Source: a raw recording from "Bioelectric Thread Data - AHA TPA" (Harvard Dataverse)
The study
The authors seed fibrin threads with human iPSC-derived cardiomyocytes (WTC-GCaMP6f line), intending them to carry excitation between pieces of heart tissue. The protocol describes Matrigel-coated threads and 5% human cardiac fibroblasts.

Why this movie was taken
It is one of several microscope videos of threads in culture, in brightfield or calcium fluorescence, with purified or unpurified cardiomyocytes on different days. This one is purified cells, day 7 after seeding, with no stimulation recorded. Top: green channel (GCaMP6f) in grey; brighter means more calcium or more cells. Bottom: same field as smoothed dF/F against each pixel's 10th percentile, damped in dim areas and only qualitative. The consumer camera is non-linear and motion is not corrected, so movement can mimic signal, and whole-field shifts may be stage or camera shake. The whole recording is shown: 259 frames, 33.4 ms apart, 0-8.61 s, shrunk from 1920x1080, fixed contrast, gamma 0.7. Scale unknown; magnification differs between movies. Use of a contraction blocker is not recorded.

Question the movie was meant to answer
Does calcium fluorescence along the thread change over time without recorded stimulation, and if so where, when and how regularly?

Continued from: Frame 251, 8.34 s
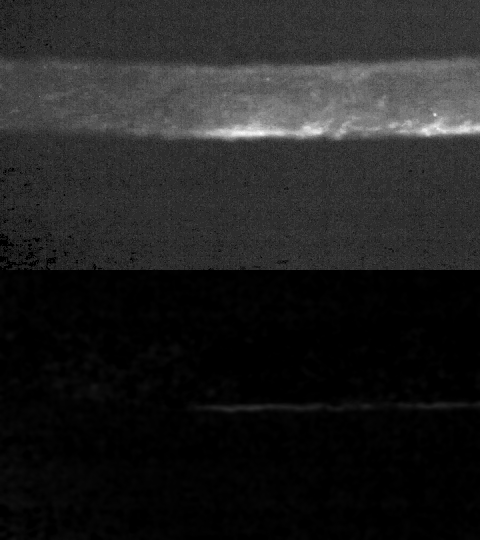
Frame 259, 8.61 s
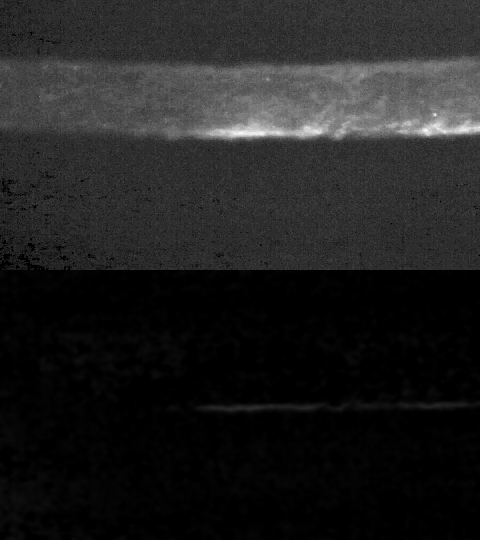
The cardiomyocytes stay at rest to the end of the recording, with no new transient by 8.61 s, about 3.2 s after the thread-wide onset. The weak dF/F mottling at the dim end only flickers, and similar faint texture lies off the thread, so I see no residual calcium decay or build-up toward another beat. The thin line beside the bright margin holds steady, so the thread has settled mechanically.

Calcium fluorescence therefore does change without recorded stimulation: one transient swept the whole visible thread from the bright end to the dim end in about 65 ms, with slower kinetics in the dimmer half. The ordered onset suggests conduction, probably through gap junctions, from a source at or beyond the bright end. More than 5 s of quiet came before it, so the shorter silence afterwards cannot tell slow regular pacing from sporadic firing. The small early patch was a local calcium event that stayed local and never repeated separately.

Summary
Cardiomyocytes on this fibrin thread stay mostly at calcium rest, fire together once, and recover. Known cardiomyocyte biology suggests that an action potential opened L-type channels and triggered store release, with gap junctions probably passing excitation on. From 0 to about 5.4 s no thread-wide transient occurs; one small patch near the bright end brightens by roughly 20-30% from about 0.5 to 2.0 s without recruiting its neighbours. GCaMP6f then rises first at the bright end, at about 5.41-5.44 s, and reaches the dim end about 65 ms later. The bright end peaks near 5.77 s and has lost half its signal by about 6.2 s, while the dimmer half peaks near 6.04-6.11 s and reaches half only at about 6.7 s, leaving near-flicker mottling by 7.6-7.8 s. SERCA and sodium-calcium exchange probably clear the calcium.

As calcium rises, the bright half first moves about 2% of the thread's width toward its own margin; from about 5.75 s the thread moves the other way, reaches about 6% in the bright half and more at the dim end at 6.54 s, and is back by about 7.4-7.6 s. This probably reflects contraction and elastic recoil; the uneven movement along the thread argues against stage movement. The cells then stay quiet until 8.61 s.

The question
The movie answers this partly. Calcium fluorescence clearly changes without recorded stimulation: compare rest at 0.00 s, a rise leading at the bright end at 5.51 s, widespread signal at 5.81 s, graded decay at 6.67 s and rest at 8.61 s. The interior rise and fall, also visible in unprocessed fluorescence, cannot be explained by edge movement. The event spans the visible thread and travels from the bright end to the dim end, so its source lies at or beyond the bright end of the field. At the 3.7 cm/s reported for other day-7 cardiomyocyte-seeded fibrin microthreads (PMC6004416), 65 ms would cover about 2.4 mm, but the scale here is unknown. Regularity is unanswered, because one event gives no interval; it was preceded by more than 5 s of quiet and followed by about 3 s. Slow pacing would fit: the day-5 purified thread in this collection fires twice, about 7.3 s apart, far slower than the 0.8 beats per second of those other microthreads.

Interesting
1. The dimmer half starts about 65 ms late but peaks about 0.3 s late and decays about 0.5 s late. Conduction explains the order of onset; slower store release or SERCA activity could explain the rest. I am confident in the order and the difference, less in its cause. Simultaneous voltage and calcium imaging with a linear, faster camera, then caffeine and SERCA inhibition, would test it.

2. Tissue just inside the bright margin is bright at rest and shows the smallest response, although it does rise with the beat. It could hold calcium-overloaded or damaged cells, or dense cells whose response is hidden by camera non-linearity or displacement. My confidence in weak firing is low. Motion-corrected ratiometric calcium imaging, viability staining and a calibrated detector would separate these.

3. Displacement peaks about 0.8 s after the bright end's calcium peak and reverses only then. Force may lag calcium, with viscoelastic fibrin and the late-peaking dim half prolonging the pull. I am moderately confident, from one cycle. Fixed reference beads, repeated beats and a myosin inhibitor such as blebbistatin would test it.

4. After the beat the bright half settles about a tenth below its pre-beat fluorescence, while the dim end returns to its starting level. Resting calcium may have crept up during the long pause and been reset, or focus may have changed slightly. Confidence is low; a ratiometric indicator over several beats would tell.

